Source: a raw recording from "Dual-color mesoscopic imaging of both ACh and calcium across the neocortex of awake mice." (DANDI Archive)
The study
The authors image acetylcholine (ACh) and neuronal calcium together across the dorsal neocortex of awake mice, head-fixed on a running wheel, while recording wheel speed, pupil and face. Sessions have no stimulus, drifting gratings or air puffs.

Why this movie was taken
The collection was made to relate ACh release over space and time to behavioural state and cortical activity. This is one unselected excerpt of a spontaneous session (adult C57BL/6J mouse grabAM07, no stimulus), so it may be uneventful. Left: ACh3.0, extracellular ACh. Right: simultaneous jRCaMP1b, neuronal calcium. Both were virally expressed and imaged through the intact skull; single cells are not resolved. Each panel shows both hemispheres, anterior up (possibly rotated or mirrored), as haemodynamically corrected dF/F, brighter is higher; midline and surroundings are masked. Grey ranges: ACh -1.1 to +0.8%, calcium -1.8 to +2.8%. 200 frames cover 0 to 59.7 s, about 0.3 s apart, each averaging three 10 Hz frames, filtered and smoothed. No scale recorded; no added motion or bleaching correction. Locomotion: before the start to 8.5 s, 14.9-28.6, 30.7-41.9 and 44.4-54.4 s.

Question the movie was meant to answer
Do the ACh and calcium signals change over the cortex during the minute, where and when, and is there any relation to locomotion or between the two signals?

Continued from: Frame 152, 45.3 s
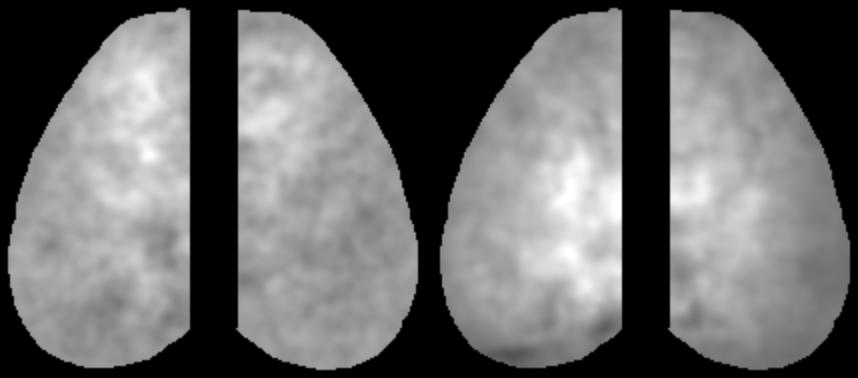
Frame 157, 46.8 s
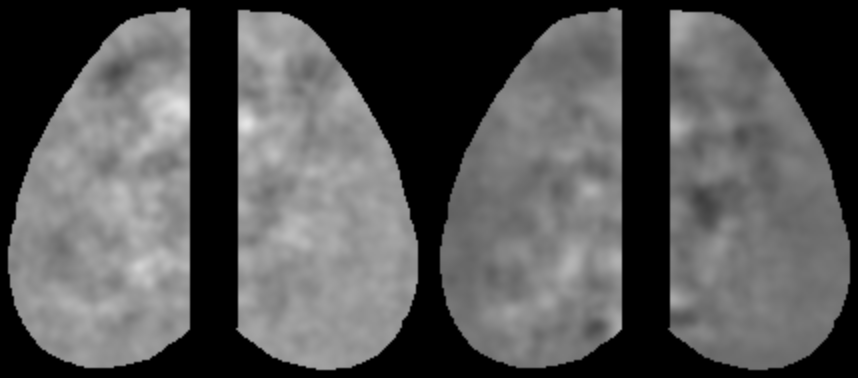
Running onset again recruits a brief cortical burst, which fades over about a second and a half although the mouse keeps running. Neuronal calcium peaks at 45.6 s, above the displayed maximum in central-medial and probable visual cortex of the first-patch hemisphere, with a weaker central focus opposite. Probable caudal retrosplenial cortex of the leading side is active too, but only about half as strongly, and it weakens sooner. Calcium is still moderately raised at 46.5 s. By 46.8 s only patches near zero remain, with a dip in central-medial cortex opposite. Adaptation or inhibition probably ends the firing, though jRCaMP1b's decay blurs when it stopped.

ACh extends from frontal and central cortex into posterior cortex at 45.6-45.9 s, overlapping the calcium peak as at 31.8 s, so arousal drive may engage both; crosstalk or residual haemodynamics remains possible. Anterior frontal ACh in the leading hemisphere meanwhile falls, lowest at 46.2-46.5 s, so running does not prevent local troughs. A fainter calcium dip there at 46.2 s could reflect shared haemodynamics. Medial frontal ACh rises bilaterally by 46.8 s as calcium fades, resembling the earlier alternation.

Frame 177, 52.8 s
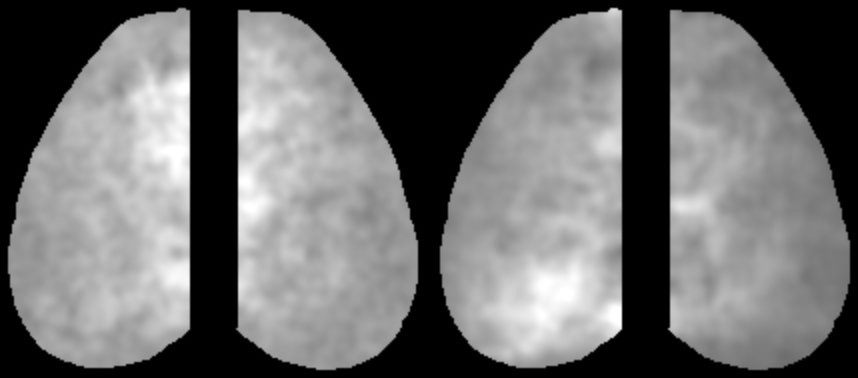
Cortical activity and frontal ACh keep fluctuating during steady running, sometimes alternating and sometimes rising together. At 47.7 s ACh is high in frontal cortex, mainly of the first-patch hemisphere, while ACh in central-medial cortex and neuronal calcium are low. By 48.0-48.3 s neurons fire strongly in probable visual cortex and the caudal midline of that hemisphere, and more moderately in central cortex of both sides, as frontal ACh fades and ACh moves back into medial and central cortex. At 50.4 s frontal ACh and central calcium are raised on both sides at once. The opposing pattern returns at 51.9 s: ACh is raised frontally while central and posterior calcium is well below zero.

Within the next 0.9 s the visual and caudal midline burst repeats at about the same strength, more weakly elsewhere. These bursts come about 4 and 8 s after running onset, so strong visual activation is not confined to onset; self-motion input or an arousal fluctuation could drive it.

At 52.8 s ACh flanks the midline rather than peaking over visual cortex, so local ACh does not set where activity is strongest. Visual ACh is only about 0.1% at both bursts, far less than at 31.5 s for similar calcium, so fixed optical crosstalk cannot be the main source of the overlaps. Outside frontal cortex the two signals tend to rise and fall together, suggesting shared arousal drive, although residual haemodynamics, especially beside the sagittal sinus, could contribute.

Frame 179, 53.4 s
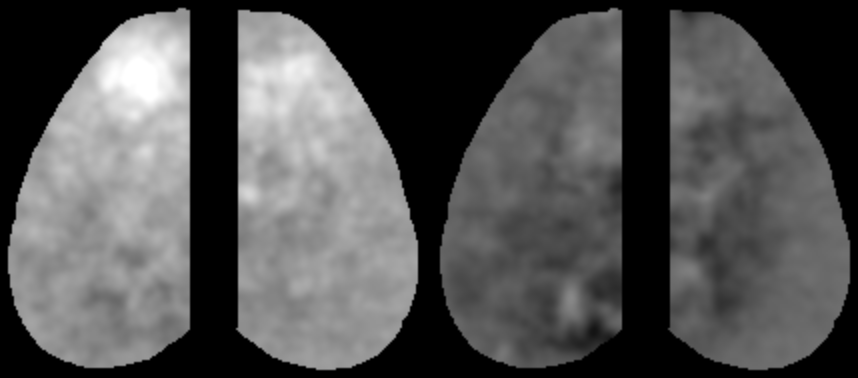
The visual burst collapses within 0.6 s and frontal ACh takes over, repeating the alternation while the mouse is still running. At 53.1 s neuronal calcium has shrunk to a band in probable visual cortex of the first-patch hemisphere and to caudal midline spots on both sides. By 53.4 s only a small visual remnant there stays above zero, and central and posterior-medial cortex is below zero, including a medial band opposite. Firing has probably stopped through inhibition or adaptation. However, jRCaMP1b signals in visual cortex take about 0.5 s to halve (PMC4846379), so a fall from near 2% to below zero this fast suggests that filtering or residual haemodynamics steepens it.

ACh moves forward over the same interval, from beside the midline to medial frontal cortex on both sides. It then peaks more laterally in frontal cortex of the first-patch hemisphere, with a weaker rise opposite. Basal forebrain axons could be releasing ACh locally there. Running continues for another second, so high frontal ACh can persist late into a bout.

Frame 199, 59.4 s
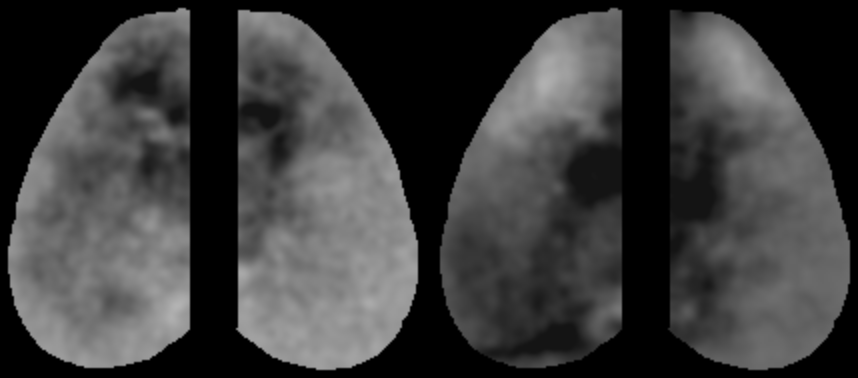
Frontal cholinergic tone drops after the last run and stays low, as at the earlier stops, but here it outlasts the swings after the first. As before, the decline starts outside frontal cortex: ACh is already falling in medial-central cortex, mainly opposite the first-patch hemisphere, by 54.3 s, just before running stops, though filtering blurs so short a lead. Frontal ACh is below zero on both sides from 54.6 s, and its core in the first-patch hemisphere stays low to 59.4 s while posterior cortex remains mostly near zero. Reduced basal forebrain release, local to frontal cortex, would fit.

Neuronal calcium fluctuates, returning near zero at 55.5 and 57.9 s. At 59.1-59.4 s it falls below the displayed minimum in central-medial cortex on both sides as anterolateral frontal cortex becomes active, first in the first-patch hemisphere, possibly with facial movement. ACh deepens medially too, but the frontal signals diverge, so one shared artefact cannot explain everything; haemodynamics may still contribute near the midline and posterior margin.

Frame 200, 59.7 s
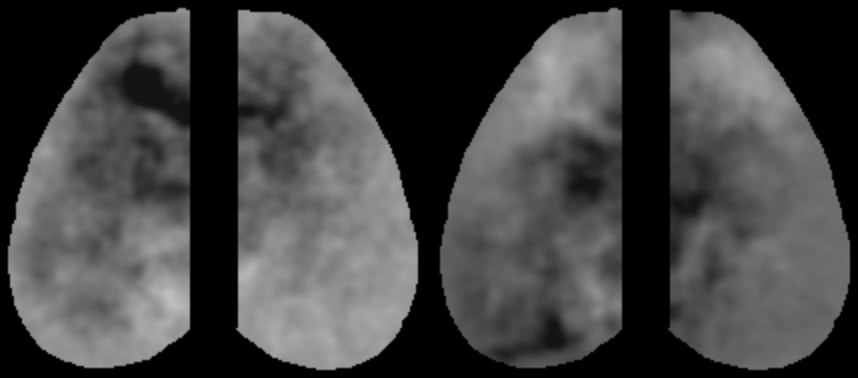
Neuronal activity begins to recover from its medial trough while frontal ACh stays low, so the two signals separate again in the resting mouse. The calcium troughs in central-medial cortex shrink to small cores on both sides within 0.3 s, and probable retrosplenial cortex moves back toward zero. Anterolateral frontal activity holds steady on the first-patch side and grows opposite, so it has lasted at least half a second there and its end is not seen. Low ACh in the first-patch hemisphere extends from its frontal core to the midline, while the opposite medial trough narrows and posterior ACh stays near zero. Local differences in basal forebrain release could explain this, although one step is close to frame-to-frame fluctuation and residual haemodynamics remains possible near the midline.

Across the minute, both signals followed running on average: frontal ACh averaged about +0.1% during runs and -0.4% at rest, and cortex-wide calcium was lower in all four pauses than in any run. On top of that, running accompanied repeated calcium bursts and rest contained brief ACh rebounds, so neither signal simply tracked locomotion. Frontal ACh led the calcium burst at all three onsets and partly alternated with calcium during runs, but with only three onsets this remains correlation, not evidence that ACh drives activity.

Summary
Basal forebrain axons release ACh across neocortex, where it modulates neuronal excitability. ACh3.0 reports this ACh and jRCaMP1b reports pooled neuronal calcium. Both signals were lower at rest than during running, and both fluctuated over seconds and by region on top of that: frontal ACh averaged about +0.1% in runs and -0.4% at rest, and cortex-wide calcium was lower in every pause than in any run.

Each of the three running onsets was followed within a second by a calcium burst through central and posterior cortex (15.6, 31.2 and 45.3 s), strongest in the first-patch hemisphere. The bursts faded within one to two seconds and recurred during steady running, including visual bursts at 48.3 and 52.8 s. Frontal ACh rose 0.3-1.2 s before each burst (14.4, 30.6 and 44.7 s), before running at the first two onsets and just after it at the third.

Near all four stops, frontal ACh fell (9.3, 28.8, 42.0 and 54.6 s), usually after ACh and calcium had begun to drop in central or posterior cortex while the mouse was still running. After the first stop it swung repeatedly, with a rebound at 11.1 s and a new trough at 11.7 s; after the last it stayed low to 59.7 s. Arousal-linked cholinergic drive probably contributes, but residual haemodynamics and movement could too: in other mice GFP alone changes by about 1% at running onset, although ACh3.0 rose about three times more (PMC12119086).

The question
The movie answers partly. Both signals clearly change: ACh most strongly in frontal cortex, calcium mainly in central, medial and posterior cortex. Both relate to locomotion: each is higher in runs than pauses, calcium bursts follow all three onsets (45.3 s shows one), and frontal ACh is low after all four stops (59.7 s shows the last). Neither simply tracks running, since ACh rose at rest (11.1 s) and calcium bursts ended mid-run.

Between the signals, the relation depends on area and timescale. Over the whole minute they correlate positively (about 0.7 within central cortex, 0.5-0.6 between frontal ACh and central or posterior calcium), largely because both fall at rest. Within steady running, anterior frontal ACh of the first-patch hemisphere is weakly opposed to posterior calcium (about -0.4). Three onsets, with pupil only as 3 s averages and no face data, cannot establish cause or a general order.

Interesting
1. During runs, frontal ACh often peaks while calcium elsewhere is low, then calcium rises as ACh fades or spreads back (34.2-35.1, 47.7-48.3, 51.9-53.4 s), with exceptions such as 50.4 s when both are high. Separate cholinergic groups may serve frontal and posterior cortex during arousal fluctuations. Confidence: low to moderate for the pattern, which is clear in one hemisphere only, and low for the cause. Test by lagged cross-correlation over many sessions, using a ligand-insensitive ACh3.0 mutant as control, then by silencing frontal cholinergic axons.

2. Frontal ACh can drop and rebound within a second while the mouse is still, with single 0.3 s steps of up to 1% (11.1-14.4 s). Whisking-linked bursts of release could do this, or movement and imperfect correction. Confidence: high that the signal swings, low on why. Test against whisker and full-rate pupil traces, with the mutant sensor and recordings from identified cholinergic neurons.

3. At the peak of the first onset burst, probable caudal retrosplenial cortex of the leading side is as active as central cortex (16.8 s), but it reaches only about half the central level in the second and third (31.5 and 45.6 s). The first peak comes later after onset, so the maps may differ partly in timing. Recruitment may depend on prior cortical state or the movement made. Confidence: moderate that the maps differ, low on why. Test with many onsets sorted by speed and prior activity, adding two-photon calcium imaging.

